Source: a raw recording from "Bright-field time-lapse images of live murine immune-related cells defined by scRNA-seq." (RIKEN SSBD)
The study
The depositors filmed single live mouse cells in bright field, then isolated each with an automated cell picker and profiled it by single-cell RNA sequencing, which gave its type. One set covers three cell lines (T cell, leukemia, hematopoietic progenitor), apparently imaged as a mixture (inferred from the file name); the other covers primary CD4+ T, CD8+ T and B cells.

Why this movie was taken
It is one recording of many, made to pair the label-free appearance of a live cell with its sequencing-based type; it was not chosen for any event. This cell was assigned to the T cell line. No treatment, stimulus or control is recorded; medium, temperature and substrate are unknown. Greyscale transmitted light, Nikon Ti2-E, 20x objective, one focal plane, no fluorescent marker; brightness is optical contrast and depends on focus. 30 frames, 1 min apart, 0 to 29 min. The field is a 32 x 32 µm crop, enlarged 4x to 0.08 µm per pixel, so fine detail is interpolated. The crop appears re-centred on the cell in each frame (inferred), so travel across the dish cannot be read.

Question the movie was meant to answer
What do the outline, size and internal texture of this cell look like over 29 min, and do they change?

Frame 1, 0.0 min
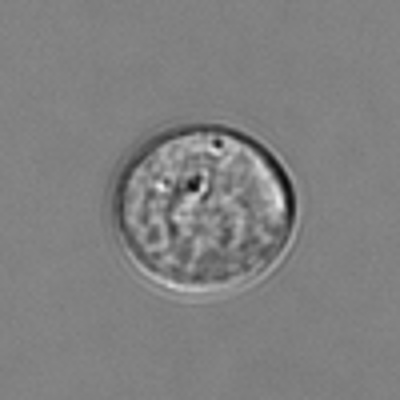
A single mouse cell, later assigned to a T cell line by its transcriptome, sits alone and rounded, with no protrusion, uropod or bleb. In such cells a contractile actomyosin cortex under the membrane works against internal pressure to keep the shape round. A smooth, closed and slightly oval outline of about 13 by 14 µm fits that state and suggests weak adhesion or none, though the substrate is unknown. Resting primary mouse T cells are usually about half this wide, so the size fits a growing, cycling line.

Contrast here comes from refractive index. The mottled interior probably combines nucleus, mitochondria and vesicles, and in lymphoid blasts a large nucleus leaves only a thin cytoplasm; I cannot trace a nuclear envelope here. Three compact, strongly refracting bodies stand out, one just beneath the membrane and two deeper, probably lipid droplets, lysosomes or other dense vesicles. The unevenly shaded rim may be partly optical, so I do not read it as polarity.

The sharp, intact border and structured cytoplasm argue for a living cell, without proving it. With no stimulus recorded, the movie tests whether this T cell holds its shape, volume and organelle arrangement over 29 minutes, or polarises, blebs or begins dividing.

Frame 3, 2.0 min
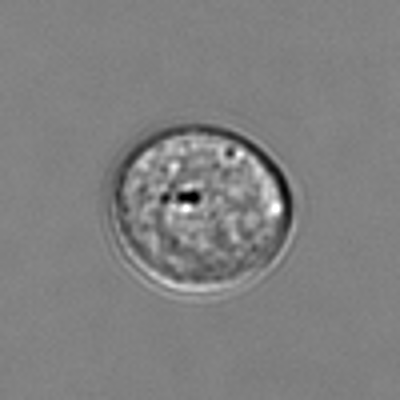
The T cell holds its shape while its contents rearrange. The outline stays smooth, slightly oval and about 13 by 14 µm, so the cortex is still balancing internal pressure, with no bleb or front-rear axis.

Inside, the dense body beneath the membrane slips about 0.7 µm one way along the cortex, then nearly 2 µm back the other way, so its movement is not steadily directed. The largest deep body shifts about 1 µm, looks round at 1 min and then elongated, with a smaller one in line beside it. Docking, fusion or splitting could give this, but so could bodies overlapping or turning in a single focal plane.

The surrounding mottling reshuffles too. Simple in-plane rotation does not fit, because the bodies move in inconsistent directions. A slight roll of a loosely attached cell, organelle transport on microtubules and active cytoplasmic jostling all remain possible. One-minute sampling would hide brief motor-driven runs, and focus also shifts at 1 min, so texture alone cannot decide.

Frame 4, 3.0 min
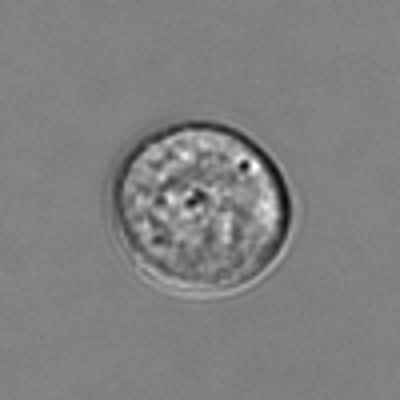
The T cell keeps its round, closed shape while its dense bodies go on shifting. The body beneath the membrane moves another 1.5 µm or so along the cortex, staying just inside it, which would suit a granule confined to the thin cytoplasm between nucleus and membrane, though I still cannot see the nucleus.

The large deep body barely travels but now shows two touching lobes on a tilted axis. That favours two closely apposed vesicles or droplets over a single fused one, although a single body tipping could look similar. Its smaller neighbour fades as well, while the cortical body sharpens, so these bodies probably lie at different depths; cell roll or focus drift could cause this, and the fading is not evidence of lost material.

The deep pair tilts opposite to the cortical body's path, again arguing against simple in-plane rotation. The outline is marginally rounder, about 13.5 µm across, too small a change to call swelling or mitotic rounding.

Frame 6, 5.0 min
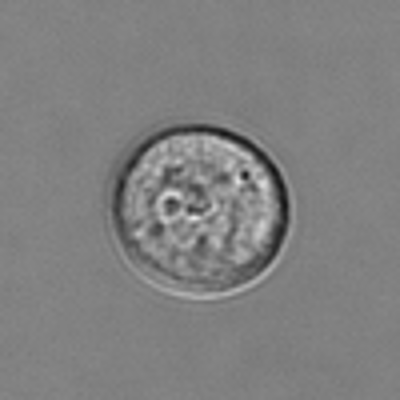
The T cell keeps its closed, only slightly oval shape, about 14 µm across, so the balance between cortex and internal pressure still holds while part of its interior turns. In the last minute the half of the cell holding the central pair's neighbours turns about 20-25° as one, with two dark bodies there sweeping about 17° and 27° round the cell centre. The body beneath the membrane is almost still for the first minute, then moves about 0.5-0.9 µm, only about 7° in the same sense. Unequal turning suits flow inside the cortex, or a roll carrying bodies at different depths, better than one motor run.

Beside the central pair, a body with a bright border about 2 µm wide becomes distinct at 4 min and clearer at 5 min. A fainter spot was already near that place, so an existing vesicle, vacuole or droplet probably came to a different focal depth; the border may be a diffraction halo, and new vacuole formation is not shown.

The two central lobes read as one strong curved bar at 4 min, then as a weaker, irregular one. They may have fused, but changing depth or orientation explains this reversal of contrast more simply, so my earlier preference for two separate bodies remains unproven.

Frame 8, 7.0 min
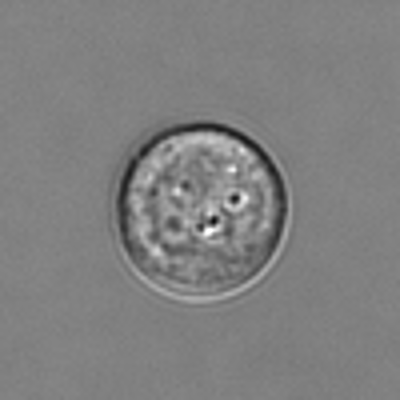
The T cell stays closed and about 14 µm across, now closer to circular than at the start, while its dense bodies converge beneath the smooth edge. A slightly oval cell relaxing or tilting could give this change, with no gain in mean width. The formerly cortical body shifts roughly 0.8 µm, then 1.4 µm, ending nearly 4 µm inside the edge. It is no longer simply hugging the membrane in this view, although it could still occupy thin cytoplasm above or below the nucleus.

The central bodies shift more than 1 µm, but along a path some 70° away from that body's, so their spacing falls from about 4 to 3 µm. A smaller body nearby hardly moves during the last minute. One shared in-plane shift or turn therefore does not fit; independent organelle transport, local jostling, or a roll carrying bodies at different depths all remain possible.

The central bar resolves again into two lobes, making the fusion considered at 5 min less likely. The bright-bordered body loses its ring by 6 min, and only a diffuse spot lies nearby at 7 min, which suits a depth change and does not show that a vacuole emptied.

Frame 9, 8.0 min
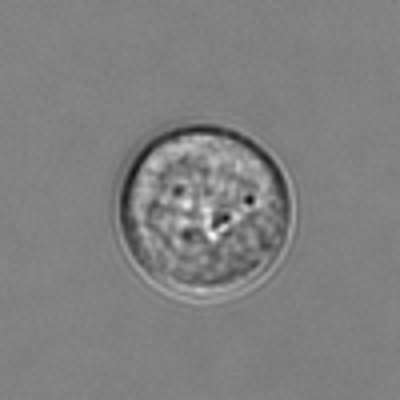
The T cell holds its round, closed outline, about 14 µm across, while its most visible bodies shift together. The formerly cortical body and the central pair each move about 1 µm toward the same side of the cell, even allowing for a small re-centring offset, and stay roughly 2.4 µm apart. The broader, fainter body beside the pair now shifts a similar distance in a partly similar direction.

This shared movement fits a partial cell roll or bulk cytoplasmic flow, but the surrounding mottling changes too much to show whether the rest of the interior went with them, and one interval cannot settle it. A smaller body farther away appears to go the opposite way, although faint neighbours make its identity uncertain.

The formerly cortical body loses most of its bright halo and now lies about 1 µm nearer the edge, so its earlier inward movement was not sustained. The central lobes look closer together, but remain unequal and distinguishable; changed tilt or focus could explain this without fusion.

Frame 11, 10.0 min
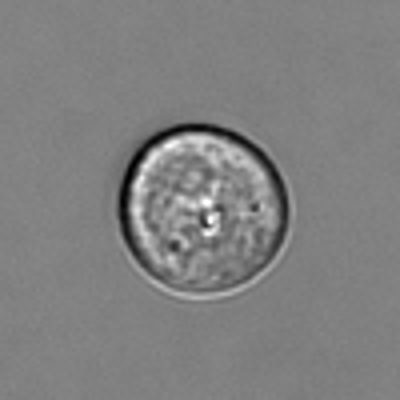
The T cell stays closed and about 14 µm across, with no bleb or protrusion, while its dense bodies pause and then move apart. A slight flattening of one flank appears by 9 min, too small to call polarisation and perhaps exaggerated by the stronger rim shading.

The formerly cortical body barely moves in the first minute, then shifts about 0.7 µm. The broader body on the far side of the central pair moves little at first, then slides over 1 µm outward, in a largely different direction. The shared drift I favoured at 8 min therefore did not continue; local organelle transport or jostling now fits at least as well, though a roll carrying bodies at different depths could also separate them in projection.

The central pair weakens, then resolves into two dark parts around a bright spot, over 1 µm apart. The lobes may have separated, but changed tilt or focus could produce this pattern; it still gives no support for fusion. The former cortical body's halo brightens and fades again, so contrast alone does not show gain or loss of material.

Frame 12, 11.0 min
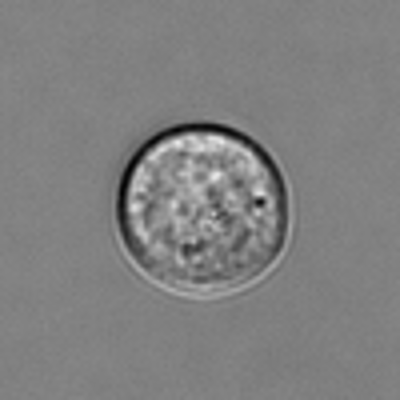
The T cell keeps its closed, round outline, about 14 µm across, and the slight flank flattening noted at 9 min has eased. That flattening was therefore transient or optical, not the start of polarisation.

Inside, the central pair loses nearly all its strong contrast within a minute, leaving small weak spots, while the formerly cortical body turns much darker and shifts about 0.6 µm, mostly toward the membrane. Opposite changes like these fit bodies at different depths seen after a roll or focus shift. The mottling changes across the whole cell too, which supports that over an event at one organelle. Dispersal of the central pair is possible, but its loss of contrast does not show fusion, secretion or breakdown.

The broader body appears as an irregular double patch about 1 µm from its last position, roughly reversing its outward slide. If it is the same body, its motion is back-and-forth, more like jostling or rocking than sustained transport.

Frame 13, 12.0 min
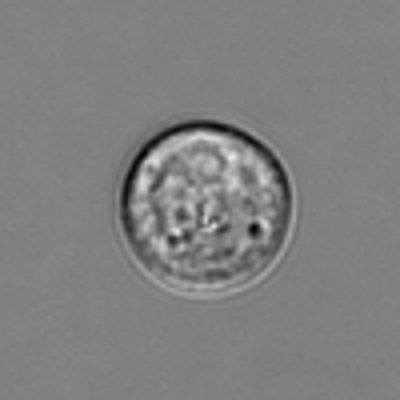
The T cell's contents now appear to turn together beneath an unchanged round outline about 14 µm across. Allowing for re-centring, the formerly cortical body moves about 2.4 µm, mostly parallel to the membrane. The double patch across the cell travels about 1.5 µm in the same rotational sense. Both sweep roughly 30° around the cell centre, and some fainter dark bodies fit that turn. In-plane rotation, rejected for earlier intervals, therefore explains much of this minute.

A loosely attached cell could spin passively, or its nucleus and cytoplasm could turn inside the cortex; a smooth outline cannot separate these. The rim shading does not turn with the contents, so it is probably optical, as suspected. Some mottling does not follow the turn, leaving room for tilt, focus change or local transport.

Strong contrast returns near the central pair's site, now as a bright spot with irregular dark parts, making the dispersal considered at 11 min less likely.

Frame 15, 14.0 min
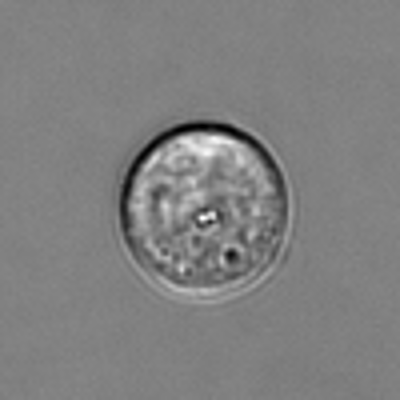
The T cell's shared turn stops after 12 min, yet one dense body goes on travelling round the cell, inside a still round, closed outline about 14 µm across. Allowing for re-centring, the formerly cortical body moves about 1.7 µm in the first minute and 1 µm in the second, dipping inward and then returning outward as it sweeps roughly 35° around the cell centre. In the first of those minutes the mottling across the cell shows no net turn, so this body moves relative to the rest of the interior in the focal plane. Local transport fits that, and so does a layer at another depth moving separately; a whole cell turning in plane does not.

The central pair stays nearly in place and shows two bright lobes, about 0.8 µm apart in both minutes. Its axis swings by at least 50° in the last minute, while the cortical body sweeps only about 10°. The pair probably turns or tips locally, perhaps tugged by cytoskeleton or jostled by cytoplasm. Its constant spacing makes dispersal or completed fusion less likely and favours two bodies held together.

The double patch across the cell can no longer be followed after 12 min, so tilt or focus change probably contributes, and its disappearance does not show breakdown.

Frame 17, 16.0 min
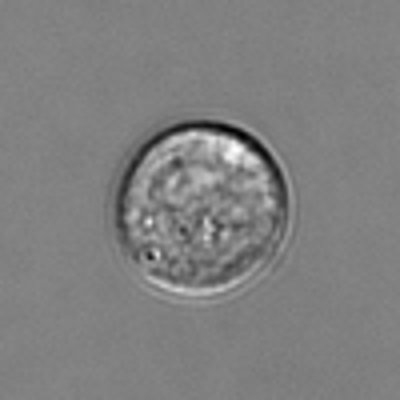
The T cell's contents turn the same way beneath a still round outline about 14 µm across, but not as one rigid unit. Allowing for re-centring, the formerly cortical body sweeps roughly 50° around the cell centre in the first minute, almost 4 µm and its longest step so far, then another 20-25°. A small cluster ahead of it and a dark streak on the same flank probably turn only 20-30° in the first minute, and the streak's remnant barely moves in the second. A roll or bulk flow probably supplies the shared turn, while differing depth or local transport adds to this body's extra travel.

This body ends within about 1.5 µm of the edge, once more beneath the membrane in projection. The rim looks broken beside it, probably through overlapping diffraction; nothing bulges or leaks out.

The central pair becomes one compact spot, then several weak, irregular spots. Alignment along the viewing axis followed by tilt or defocus could explain this, so neither fusion nor dispersal is shown.

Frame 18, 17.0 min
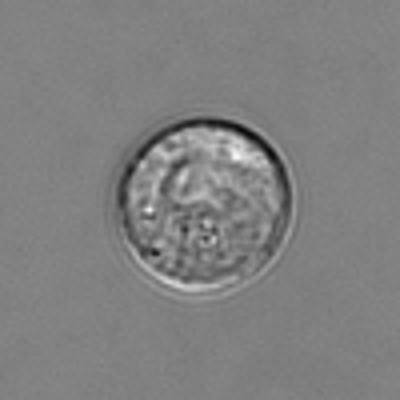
The T cell's internal turn nearly stops this minute, beneath an unbroken round outline still about 14 µm across. Once re-centring is allowed for, the formerly cortical body and a small dark body between it and the central pair hardly move, while a bright body near the adjacent flank shifts about 0.7 µm along the edge. The shared turning therefore came in bursts, and this lone mover suggests local transport or jostling, or a different depth.

The rim beside the cortical body is continuous again as that body loses its bright halo, supporting overlapping diffraction over a membrane break. At the central site, a bright spot and a ringed dark spot now lie about 1 µm apart, making both dispersal and fusion less likely.

A curved border about 3 µm long sharpens away from this granular region. It lies close to where the dark streak stood at 15 min and faded at 16 min, with a bright line along its inner side both times, so it is probably the same structure returning to focus. It may be part of the nuclear edge or a nuclear fold, but it cannot be traced as a complete envelope.

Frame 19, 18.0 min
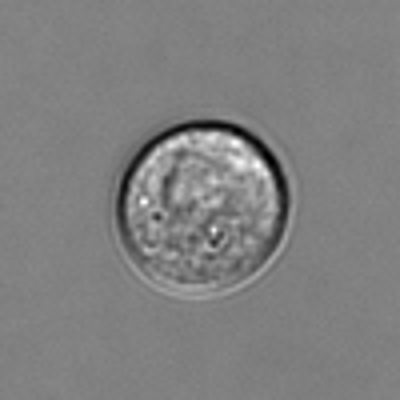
The T cell's dense bodies resume shifting in separate groups, inside a round outline still about 14 µm across. Allowing for re-centring, the central pair and the small dark body beside it move together by about 0.8-0.9 µm, while the bright flank body slides a similar distance along the membrane in a different direction. Such opposed motion does not fit rigid in-plane rotation; a roll carrying bodies at different depths, or local cytoplasmic flow, is more likely.

The formerly cortical body can no longer be identified securely. It may be a faint ringed patch about 0.9 µm farther along the edge, or a sharp dark spot nearly 3 µm away, so its loss of contrast does not show breakdown. The rim darkens nearly all round, so focus probably changed too.

The curved border persists, now about 4 µm long, with a fainter arch continuing from one end. Its persistence strengthens the case for a nuclear edge or fold, with the conspicuous granules lying outside it, but the envelope remains incomplete.

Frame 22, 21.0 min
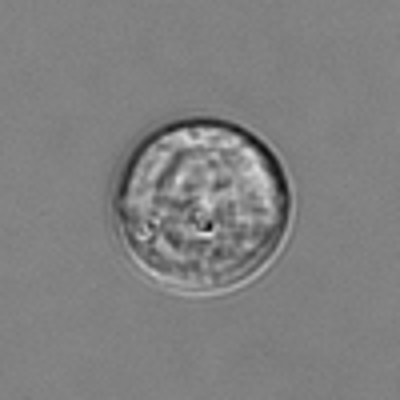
The T cell's probable nuclear edge turns separately from its granules in the last minute, inside a round outline still about 14 µm across. The curved border persists, and between 20 and 21 min it tilts with the mottling around it by about 20°, then bends into a faint arch about 6 µm long. The granules do not follow: the flank body keeps its angle, and the central pair moves the other way. Border and mottling moving as a unit support a nuclear edge or fold, still incomplete. The nucleus may turn within the cytoplasm, or two depths may move apart as the cell rolls.

Near the flank, a strong ringed body about 1 µm across appears at 19 min between the earlier bright body and dark spot; overlap or a depth change could produce it, and merger is not shown. It moves about 1.5 µm inward and along the edge by 20 min, then about 1 µm outward, becoming a fainter, irregular cluster. The central pair changes from a two-lobed bar to a compact dark spot beside a bright patch, so tilt plus local jostling remains likely.

Small kinks appear on opposite flanks only at 21 min; without sustained narrowing, they do not show a cleavage furrow and may be optical.

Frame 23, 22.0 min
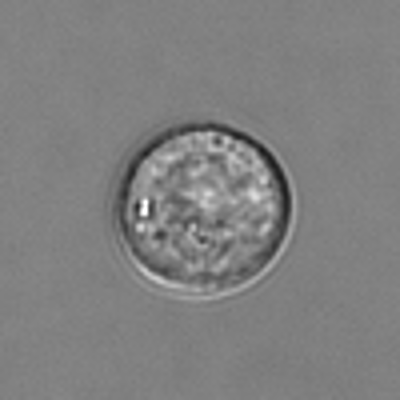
The T cell's interior turns a further step, roughly 20°, as a different layer probably comes into focus, inside a closed round outline still about 14 µm across. Both flank kinks from 21 min are gone, so they were transient or optical and not the start of cleavage.

The irregular flank cluster gives way to an intensely refracting bar about 1.3 µm long, roughly 1.5 µm inside the edge, with a bright spot and a dark spot nearby. The cluster's site and the bar lie nearly 20° apart round the cell centre, about 2 µm along the membrane. The central pair shifts about 0.9 µm through a similar angle, and the mottling around the probable nuclear border turns the same way. That agreement favours the bar being part of the same cluster, carried round and tipped; a separate body coming into focus is still possible, and fusion or splitting is not shown. Unlike the minute before, border and granules now move in the same sense. The pair's dark member weakens, while small dark spots sharpen beneath the membrane on the far side of the cell.

The curved border fades to a broken trace. Tilt or focus change explains this more simply than nuclear envelope breakdown, since the whole mottling changes too.

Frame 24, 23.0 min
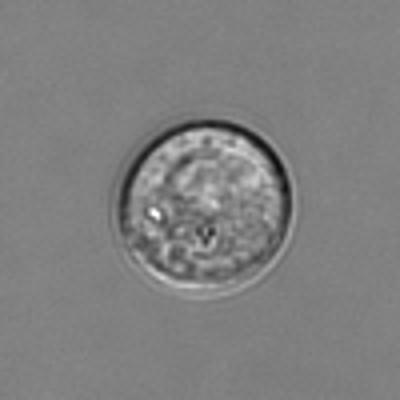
The T cell's interior turns back by about 10° inside a closed, round outline still about 14 µm across, and a probable nuclear edge returns to view. The strongly refracting flank body moves about 0.9 µm, mostly inward, ending nearly 3 µm inside the edge, and changes from a bar to a compact, tilted spot. Tipping could explain the shape change; splitting is not shown. The central pair shifts about 0.5 µm and now shows three dark points around a bright core. Both sweep about 8° opposite to the previous minute's turn, and the mottling near the nuclear border turns back by a similar amount, so the interior rocks back and forth here and does not spin steadily. The flank body's inward step needs tilt or local transport as well.

A dark curved band about 5 µm long, continued by a fainter bright arc, now runs 2-3 µm inside the membrane, with small dark bodies between. This layout suits nucleus and thin cytoplasm, and makes envelope breakdown at 22 min still less likely, although the boundary remains incomplete. The darker rim suggests that focus helped reveal it.

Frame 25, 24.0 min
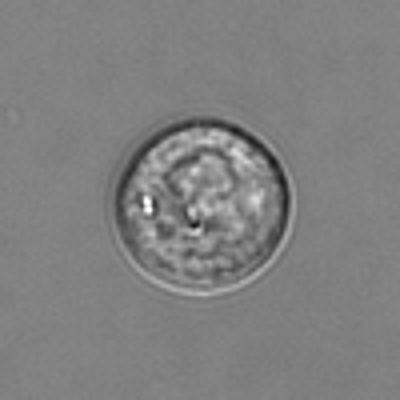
The T cell's interior swings round again by roughly 15-20°, reversing the last minute's turn, beneath a closed, round outline still about 14 µm across, while the probable nuclear border becomes more complete. Allowing for re-centring, the strongly refracting flank body moves about 0.6 µm, slightly outward, and the central pair about 1.1 µm, partly toward the cell centre. Both go the same way round the cell as the mottling, the flank body through a smaller angle. A back-and-forth turn therefore fits much of this minute, with tilt or local flow adding the pair's inward step. The flank body now shows two lobes about 0.7 µm apart. A turning doublet is enough to explain this, so splitting is not shown.

The curved band now forms a horseshoe-shaped contour about 10 µm long, enclosing a region roughly 5 µm wide and opening toward the central pair. This is small for the whole nucleus of a lymphoid blast, so my earlier nucleus-and-thin-cytoplasm reading was too simple: a nuclear lobe, fold or off-centre optical section is more likely, and a large vacuole remains possible. The rim shading also changed, so focus probably helped reveal the contour, and rapid nuclear reshaping is not shown.

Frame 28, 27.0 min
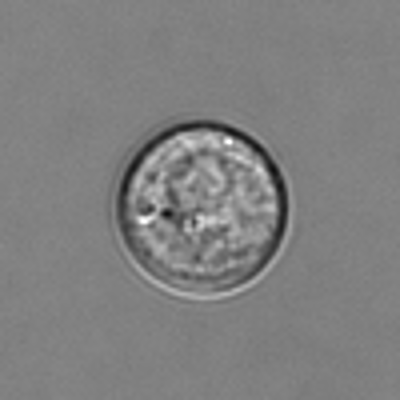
The T cell pauses its bulk turning while its granules rearrange locally, inside a closed, round outline still about 14 µm across. From 24 to 26 min the mottling hardly changes from one minute to the next, the quietest stretch so far. The central pair stays within about 0.5 µm of its site throughout, and the curved contour also holds its place, so the turn seen at 24 min does not continue.

The flank body barely moves in the first minute, then becomes several weaker spots, and by 27 min a bright crescent capped by a dark part, with a sharp dark spot about 1.5 µm farther inward. Its two lobes may have separated, but a faint dark body already lay near that inner place at 24 and 25 min, so a depth change is at least as likely.

The contour looks almost closed at 25 min, about 5 µm wide, then breaks up again. A nuclear lobe or section passing through focus fits, a vacuole remains possible, and the fading does not show envelope breakdown. The thicker, darker rim at 27 min points to focus change as well, so the slightly tighter outline is not evidence of shrinkage.

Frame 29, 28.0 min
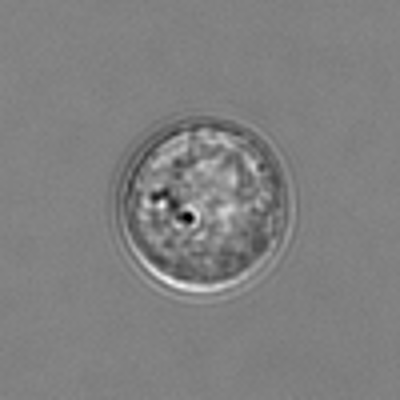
The T cell's granules draw closer together inside a closed, round outline still about 14 µm across, ending the local pause of the previous minutes. Allowing for re-centring, the flank body moves about 1.2 µm, partly inward, while the central pair's site, if the same bodies still mark it, shifts about 0.7 µm toward it. Their spacing falls from about 4 to under 3 µm, with a smaller dark body between them. Opposed motion does not fit an in-plane turn. Transport toward a shared site is possible, but so is a tilt that shortens their distance in projection.

A very dark, ringed body now occupies the central site. It may be the central pair stacked or refocused, or the sharp inner spot from 27 min moved about 1.6 µm; fusion is not shown. The curved contour is lost in changed mottling, and the dark rim thins sharply, so focus or tilt explains its loss better than nuclear breakdown.

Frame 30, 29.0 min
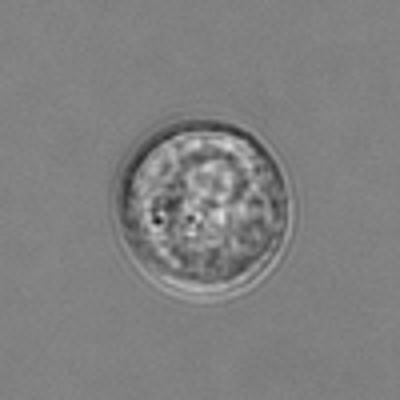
The T cell ends the recording closed and round, about 14 µm across, with its granules still rearranging. Allowing for re-centring, the flank body, if correctly matched, slides about 1.5 µm roughly along the membrane and becomes a compact dark spot, while the central site moves less than 0.5 µm. They remain nearly 3 µm apart, so the approach at 28 min did not continue, and unequal movement again suggests tilt or local transport. The very dark central body weakens to a small spot beside bright patches; the changed rim favours refocusing over dispersal.

A dark arch about 5 µm wide returns around a mottled, bright-bordered area, arguing further against nuclear breakdown at 28 min. A nuclear lobe or section is still likely, a vacuole possible.

Across 29 minutes, the cell keeps its outline and size, with no sustained polarisation, blebbing or cleavage furrow, while its texture changes continually. That fits a living, weakly adherent cell with a mobile interior, though roll, active transport and focus drift cannot be separated.

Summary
This T-line cell stayed a closed, rounded body while its contents moved almost continuously. A contractile cortex balancing internal pressure, with weak adhesion, would explain the shape, though neither was measured. The outline began slightly oval and became a little rounder by about 7 min, keeping a mean width near 14 µm, and showed no sustained bleb, polarity or furrow. Slight flank changes at 9 and 21 min were gone by 11 and 22 min.

Dense bodies, probably lipid droplets, lysosomes or similar vesicles, shifted by up to about 4 µm per minute. One left its place beneath the membrane by 7 min and was beneath it again, on another flank, at 16 min; matched minute to minute, it swept about 220° round the cell in one sense between 1 and 16 min, in uneven steps. The interior as a whole turned about 30° in two separate minutes, 11 to 12 and 14 to 15, and had nearly stopped by 17 min. From 20 to 24 min the region round a curved border turned about 20° twice, went back about 10°, then forward again, and was quiet from 24 to 26 min. Partial cell roll, cytoplasmic flow and organelle transport could each contribute. The border, seen intermittently from about 15 min, is probably a nuclear lobe or fold; its fading did not show envelope breakdown.

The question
The movie answers this partly. Outline and size are clear: a single, smooth, nearly round cell about 14 µm across, with no reliable growth or shrinkage (compare 0, 8, 16, 22 and 29 min; the slightly narrower rim at 28 and 29 min comes with a focus change). The early rounding is slight and could be a tilted oval cell. Internal texture is granular and mottled, with a few strongly refracting bodies, and it clearly changes (8, 16, 22 and 29 min). How much of that change is biological remains unclear, because focus and orientation also alter contrast, as at 11 and 28 min. Three other T-line cells from the same set had bulging, irregular outlines that changed during their recordings, so this cell's smooth, steady edge is not a mark of the line. Re-centring prevents any judgement of migration.

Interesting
1. The interior turned in short bursts, and not as one piece. Between 12 and 13 min one body swept over 20° while the mottling did not turn. The cell may roll passively, or its nucleus and cytoplasm may turn inside the cortex. I am fairly sure of the shared turns at 12 and 15 min, but not of their cause. Membrane-bound beads plus a nuclear dye, imaged in 3D with and without nocodazole, would separate these.

2. The central pair swung by at least 50° between 13 and 14 min while staying about 0.8 µm apart, and two-part forms recurred later. Tethered droplets or lysosomes are possible. Confidence is moderate for 12 to 14 min and low for later identity. Lipid-droplet and lysosome dyes with fast z-stacks would test contact and fusion.

3. A curved border turned about 20° between 20 and 21 min with the mottling around it, while nearby granules did not follow. It formed a horseshoe about 5 µm wide at 24 min, and a similar arch reappeared at 29 min. A nuclear lobe or fold is likely, a vacuole possible; confidence is moderate that a real structure exists, low on its identity. A live DNA dye with a nuclear-envelope marker would decide.

